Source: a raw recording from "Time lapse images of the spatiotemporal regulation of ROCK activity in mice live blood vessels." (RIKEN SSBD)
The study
Subcutaneous arterioles of living mice are imaged by two-photon microscopy before and after focal laser ablation, used as a model of vasospasm. Different mice carry FRET biosensors for ROCK, ERK or PKA, or a calcium sensor in smooth muscle; some receive drugs.

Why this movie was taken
It is one of several ERK-sensor ablation recordings, made alongside those of the other sensors; no drug is listed. Top: grey, total sensor fluorescence (structure); blue, second-harmonic signal of collagen or striated muscle (inferred). Bottom: FRET/CFP ratio relative to baseline, blue 0.8 through green 1.05 to red 1.3 (higher = more ERK activity), grey where saturated. The sensor is in many cell types, including blood cells; the ratio is uncalibrated and unreliable in burned tissue and flowing blood. Single optical plane, 145 x 36 µm, 0.284 µm/pixel; 39 frames, 5.01 s apart, 0 to 189 s. Frames 1-10 are baseline; 11-14 are black (no images). Ablation is inferred to fall in this pause, at an unrecorded moment; imaging resumes at frame 15 (69 s). No motion or focus correction, so shifts of several percent in ratio may be artefacts.

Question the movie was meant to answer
Do ERK activity and the vessel's structure change after focal laser ablation, and if so where and when?

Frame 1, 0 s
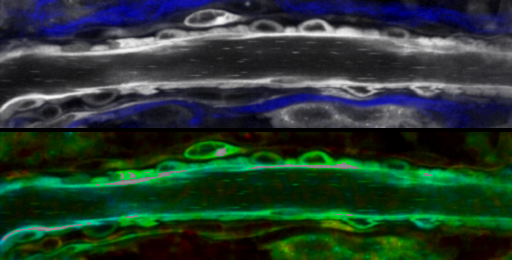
The subject is a living subcutaneous arteriole cut lengthwise, with a lumen about 8 to 13 µm wide along its length, widest near the middle of the segment. A thin endothelium lines the blood. Around it smooth muscle cells wrap circumferentially, so the plane cuts them crosswise into the row of rounded profiles studding the wall. Cells with dark centres, probably nuclei that exclude a cytoplasmic sensor, sit in or just outside this layer; some may be perivascular cells such as fibroblasts or macrophages. Second-harmonic bands, probably collagen, flank the vessel.

Smooth muscle tone sets arteriolar diameter: in other work, calcium activates myosin light-chain kinase, while ROCK restrains myosin phosphatase and so sustains contraction (PMC12650322). ERK is a slower kinase, usually switched on over minutes by growth factors, stretch or injury signals such as ATP. Ablation will test whether focal damage narrows this vessel, and whether ERK rises in the wounded wall, spreads along it, or lags behind any constriction.

For now the arteriole is open and perfused: the lumen is wide, the wall is smooth and continuous, and short axial streaks mark sensor-bearing blood cells, perhaps platelets, moving fast. ERK reads near baseline across the wall, with slightly lower values along parts of the endothelium. The brightest endothelial strips are saturated and cannot be read.

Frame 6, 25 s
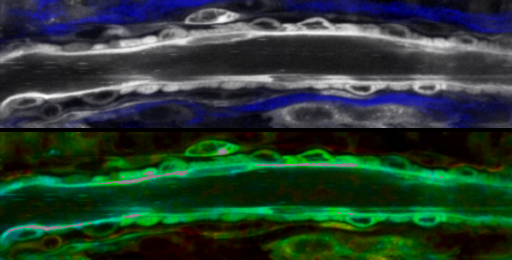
The arteriole is holding a steady tone. Its lumen keeps about the same width over these 25 s, with no progressive narrowing or dilation, so contraction and relaxation in the smooth muscle are probably balanced against blood pressure. Blood cells still leave short axial streaks in every frame, more in some than in others, so flow continues, though the counts are too erratic to give its speed.

ERK activity also stays near baseline: smooth muscle and perivascular cells show no rise that persists or spreads. The endothelium keeps its slightly lower ratio, which in an uncalibrated sensor need not mean lower kinase activity.

Smooth muscle profiles open, flatten and recover between frames, and the endothelium on one side now looks doubled. Breathing or pulse probably shifts the wall through the imaging plane, cutting the same cells at different levels; they are not reshaping. Any injury response must exceed this flicker and persist.

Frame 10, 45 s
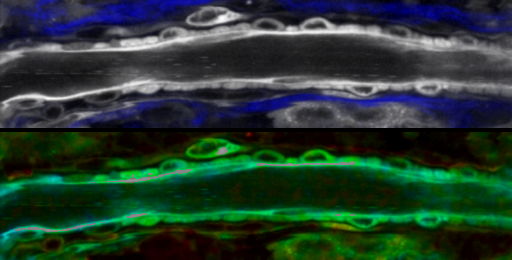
The arteriole is still open, perfused and holding its tone as the baseline ends. Its lumen keeps about the same width, and the smooth muscle layer and endothelium stay continuous, so nothing suggests that contraction has begun before the injury.

Blood continues to flow. At 30 and 35 s some short streaks form evenly spaced, slightly slanting rows, probably one fast cell caught on successive scan lines, so the number of streaks can overstate the number of cells.

ERK activity shows no lasting rise in smooth muscle, endothelium or the large granular cells outside the collagen. The uneven ratio among these cells has persisted and is not a response.

Two smooth muscle or perivascular profiles collapse at 40 s and reopen by 45 s without any narrowing of the lumen, and the doubled endothelium is single again. That rapid, reversible change supports tissue motion through the imaging plane rather than contraction.

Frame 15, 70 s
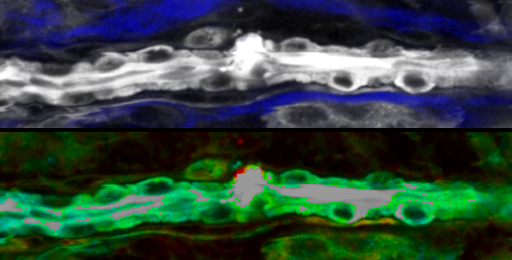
The arteriole has been wounded and has clamped shut. One wall now carries a saturated burn, and on both sides of it the open lumen has given way to bright axial strips, probably endothelium folded and pressed together; the thick strip on one side of the burn may also include trapped platelets. The outer wall has narrowed too, and a perivascular cell has moved inward with it, while the collagen and granular cells across the vessel hold their places, so constriction explains this better than a shifted plane. The smooth muscle layer looks thicker and some nuclei rounder, as expected of shortening cells. Calcium entry and ROCK probably drive it, but neither is measured here. No flow streaks remain, so perfusion has probably stopped or nearly so.

ERK in readable muscle stays within about 3% of its own baseline, no more than such a change of shape and plane could produce. The perivascular cell beside the burn already reads a few percent higher than before, but it is dimmer and cut differently, so this is provisional. The high rim at the burn is unreliable. Contraction was therefore complete without a detectable ERK rise in the muscle, although a brief rise within the unseen gap cannot be excluded.

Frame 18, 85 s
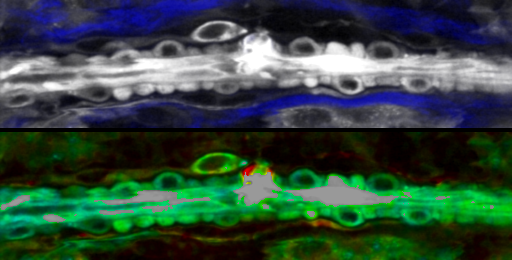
The arteriole stays clamped shut, with no sign of reopening 15 s after it was first seen closed. Pressed-together endothelium still fills its core with axial strips and only slit-like gaps, and no clear blood-cell streaks return, so the smooth muscle is probably sustaining force rather than giving a brief twitch. In other work, ROCK supports this by restraining myosin phosphatase.

Between 75 and 80 s many smooth muscle profiles become separate, round beads bulging from the wall. Shortened cells should look thick and round like this, but by 85 s the perivascular cell beside the burn also opens into a clean ring around its nucleus, and overall vessel width barely changes. The tissue therefore probably shifted through the plane, revealing existing contraction rather than a new wave of it.

ERK in readable smooth muscle remains near its baseline, with no spread from the wound. The perivascular cell still reads a few percent above its own baseline now that it is bright again, so dimness alone does not explain the offset, but the shifted plane keeps this provisional. The burn's high rim remains unreliable.

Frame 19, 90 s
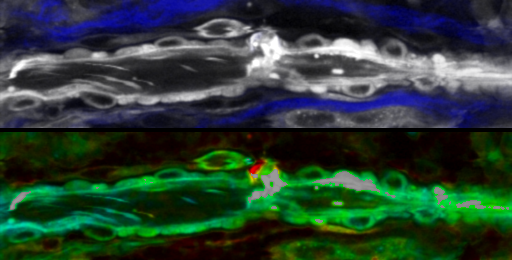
The arteriole is reopening, unevenly. Within 5 s the blood has regained a wide lumen on one side of the burn. On the other side a narrower channel tapers into a segment that is still clamped shut. The outer wall has moved outward while the collagen and granular cells across the vessel largely hold their places, so this is real widening, not just a shifted plane. The endothelial strips have separated into thin linings, supporting the earlier reading of folded endothelium.

Blood-cell streaks return in the wider segment, fanning from its far end toward the burn and all leaning the same way, as if blood is entering there. Pressure has probably forced open a muscle that was weakening or overpowered: its beads are now stretched flat. Active relaxation could contribute. Burned material reaches into the lumen and may obstruct flow past the wound.

ERK in smooth muscle stays near its baseline, so reopening also precedes any clear rise there. The perivascular cell still reads slightly higher, despite changing shape.

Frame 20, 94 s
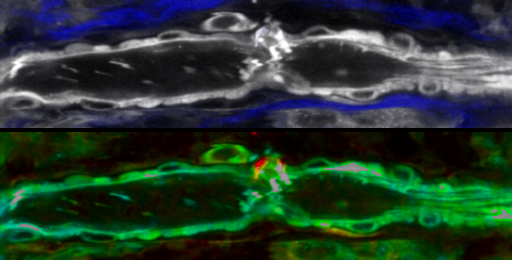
The arteriole is being pushed further open, and the opening has reached beyond the wound. The segment between the burn and the clamped end has widened from about 5 to 8 µm to about 12 to 13 µm, regaining its baseline. The broad segment leading to the burn is now about 14 to 15 µm wide, against roughly 10 to 11 µm before the injury, so it has overshot. The endothelium has smoothed into a thin lining, and several nucleated wall cells are squashed into crescents, as expected if blood pressure is stretching muscle that has lost force. The perivascular cell has ridden outward with the wall while the collagen stays put.

Two narrowings remain. At the burn, damaged material and an inward-bulging opposite wall form a waist. Further along, the endothelium is still folded into axial strands, now with clearer slits, so that muscle may be starting to yield. Blood cells still streak through the broad segment, but only one faint blur lies beyond the burn, so flow there may be poor.

ERK stays near baseline in smooth muscle despite this stretch; in the bladder, distension likewise raised ERK in the lining but not in the muscle (PMC5112504). The perivascular cell remains slightly higher, without spread.

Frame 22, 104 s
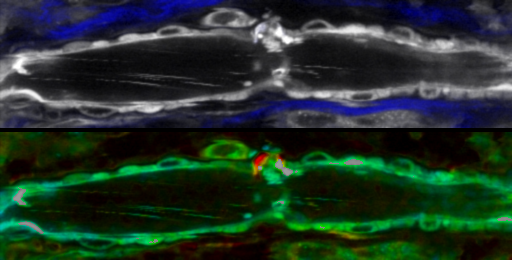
The last clamped segment has given way, so the arteriole is open along nearly its whole visible length. Its endothelial folds first separated around wide slits, then spread into a thin lining around a lumen of about 9 to 10 µm within 10 s, roughly its baseline width. The broad segment has distended further, to about 17 to 18 µm, well beyond its baseline of about 10 µm. Blood pressure is probably still stretching muscle that has lost force, though active relaxation could contribute. The far end of the broad segment stays pinched to about 4 µm, where the lumen was about 10 µm before the injury.

Blood now passes the wound: cells on both sides changed from short, slow-looking marks to long, thin axial streaks, consistent with faster flow once the outlet opened. The burned material that had crossed the lumen bent, then mostly withdrew to the injured wall, perhaps swept aside by blood. A remnant is left on the inward-bulging opposite wall, so a waist persists.

ERK shows no rise in smooth muscle, despite greater stretch and returning flow. The perivascular cell remains slightly higher, without spread.

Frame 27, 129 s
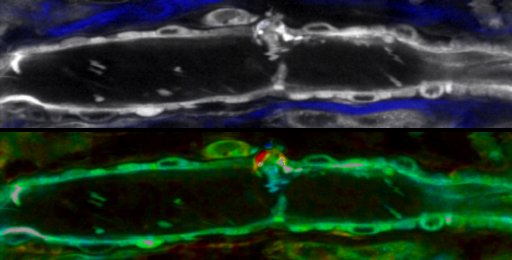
The arteriole's last segment has briefly tightened again while blood slowed almost to a halt. Its lumen shrinks from about 9 to 10 µm to about 5 to 8 µm at 124 s and is recovering to 8 to 9 µm by 129 s. The outer wall moves inward by about 2 µm, the endothelium refolds into axial strands and a wall-cell nucleus rounds up, so this is real narrowing, not just a shifted plane. Renewed muscle contraction or a fall in distending pressure could cause it; calcium and pressure are not measured.

The slowing came first. By 109 s the long axial streaks have given way to compact or jagged cell profiles on both sides of the wound, and at 119 s cells hardly lean at all, as if nearly stationary. By 129 s they slant again, so blood is moving. A plug at the burn probably adds resistance: material hangs further into the lumen, while a pillar on the opposite wall lengthens until the two nearly meet. Platelets and damaged tissue could build it, as could the bright clumps along the endothelium beyond the burn, but neither is identified.

The broad segment stays distended at about 18 to 19 µm, so the renewed narrowing is local. ERK shows no lasting rise in smooth muscle, and the perivascular cell remains slightly higher, without spread.

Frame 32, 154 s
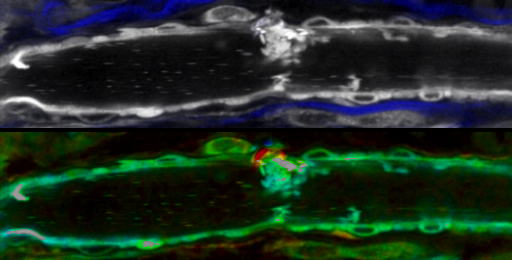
The arteriole's last segment has fully yielded while a probable clot builds at the wound. Its endothelial strands clear, and its lumen widens from about 9 to 14 µm, past baseline, as the outer wall moves outward too, so the brief tightening did not last. Blood pressure is probably stretching weakened muscle here too, and the broad segment remains distended at about 19 to 20 µm.

Blood flow comes and goes: cells leave fast axial rows at 134 to 139 s, slow compact or slanted shapes at 149 s, and dashes again at 154 s. Flow persists with the plug at its largest, so the plug alone no longer explains the earlier slowing; changing upstream supply could contribute.

The mass at the burn is swept along the wall at 134 s, then thickens abruptly between 149 and 154 s, leaving a gap of about 3 µm. Clumps also line the endothelium beyond it, and one now stands on the opposite wall. Adhering platelets would explain this, but they are not identified.

ERK shows no lasting rise in smooth muscle, and the perivascular cell remains slightly higher.

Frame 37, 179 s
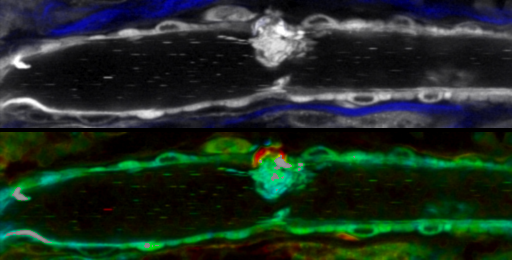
The probable clot is consolidating at the wound without stopping flow. Its loose fringe draws in or is shed, leaving a denser, rounded mass by 179 s. The gap to the pillar on the opposite wall stays narrow, about 3 µm or less, and the pillar bends from frame to frame as if blood is pushing it; clots in other injured vessels also deform and shed under flow (PMC10771506). Platelets packing together would explain the compaction, but their identity is unproven.

Adhesion elsewhere is brief. The clump standing on the opposite wall at 154 s is gone by 159 s. A row of small bodies sits on the endothelium before the wound at 159 s; one keeps its place to 164 s, and the row has cleared by 169 s. These cells were therefore loosely held rather than stable deposits.

Blood nearly stalls at 159 s, moves again at 164 s, then at 169 s the cell profiles before the wound lean the opposite way, suggesting slow backflow. Forward movement returns by 174 s and ends in fast axial dashes at 179 s. The mass persists throughout, favouring fluctuating driving pressure or supply.

The arteriole remains dilated, about 20 µm before the wound and 15 µm beyond, so tone has not recovered. ERK shows no lasting rise in smooth muscle, and the perivascular cell stays slightly higher. Granular cells outside the collagen read about 3% higher from 174 s, but the widening vessel has pushed them partly out of view, so this is not a secure response.

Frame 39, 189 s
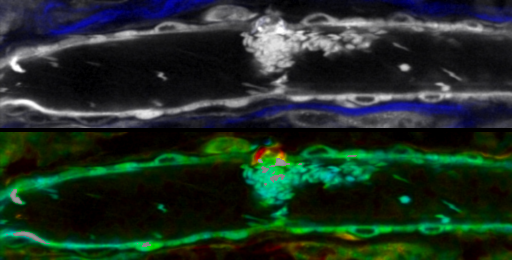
The probable clot is growing again at the end of the recording, now spreading along the injured wall. By 184 s a tail of small bodies extends more than 20 µm beyond the mass. It remains attached at 189 s while the main mass stays large, so the tail is not simply the mass sliding along. The bodies are separate ovals about 3 µm long, some up to 4 µm, compatible with platelets that are clumped or spreading, but not proof of them. Their side of the wound suggests they gather in the downstream lee, if blood enters through the broad segment.

The mass now almost meets the opposite pillar in this plane. Yet blood leaves fast axial dashes on both sides at 184 s, so channels outside the plane probably remain open; by 189 s cells are compact or slanted and slow.

The arteriole stays dilated, with no renewed spasm. ERK shows no lasting rise in smooth muscle, the clotting bodies read no higher than the wall, and the perivascular cell stays slightly higher without spread. Over these two minutes, constriction, dilation and clotting all unfolded without a detectable ERK wave; a later response remains possible.

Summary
Smooth muscle tone sets this arteriole's diameter against blood pressure, while its endothelium lines the blood. From 0 to 45 s the muscle held a steady lumen, 8 to 13 µm wide along the vessel. By 70 s one wall was burned and the vessel had clamped shut, its endothelium apparently folded into axial strips. In other work, calcium starts such contraction and ROCK sustains it (PMC12650322); neither was measured here. Closure persisted through 85 s. From 90 s the arteriole reopened segment by segment, and flow crossed the wound by 104 s. Blood then slowed, and the last segment briefly tightened again at about 124 s before yielding. The wall distended to about 20 µm before the wound, roughly twice its baseline there, and 15 µm beyond by 179 s, probably because pressure stretched muscle that had lost force. Small bodies, probably platelets, accumulated at the burn, mainly from 154 s, and extended along the wall by 184 s. Blood repeatedly slowed and sped up, with probable backflow at 169 s. ERK in smooth muscle stayed within about 3% of its own baseline throughout.

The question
Partly answered. Structure clearly changes: the vessel is open through 45 s, closed at 70 to 85 s, reopening from 90 s, over-dilated later, and partly blocked by a mass at the wound at 154 to 189 s. Constriction began within the unrecorded gap, so its onset and any very brief ERK response are unknown. In readable smooth muscle and endothelium, no lasting or spreading ERK rise appears from 70 to 189 s. The high rim at the burn is unreliable. The adjacent perivascular cell reads a few percent higher from the first frame after injury, and granular cells outside the collagen from 174 s; both shift in the plane, so both are provisional. This shows that large diameter changes occurred without a detectable ERK wave, not that ERK is uninvolved: small changes or a response after 189 s could be missed.

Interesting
1. The muscle yields in steps and overshoots: the last segment opens after the others, tightens once more at 124 s, and all end wider than baseline. This could mean local exhaustion, injury or active relaxation, with falling pressure an alternative for the brief tightening. The overshoot is clear, its cause is not. Another ERK recording of the dataset stays clamped to its end at 188 s, so early yielding is not universal. Calcium and ROCK imaging, upstream pressure measurement and a later constrictor challenge would separate these.

2. The probable clot grows a tail on one side, while a pillar stands on the opposite wall and flow fluctuates on both sides of it, apparently reversing at 169 s. Platelets may gather in the downstream lee while supply varies upstream, where the broad segment's far end stays pinched. Growth is certain; identity, flow direction and the reversal are moderately likely. Platelet labelling, platelet depletion and fast line scans along the vessel would test this.

3. The perivascular cell beside the burn reads slightly high from 70 s. It could be an early local sensor of damage, but confidence is low because its shape and imaged depth change. Volumetric imaging, an ERK-insensitive control sensor, MEK inhibition and longer recording would test it.

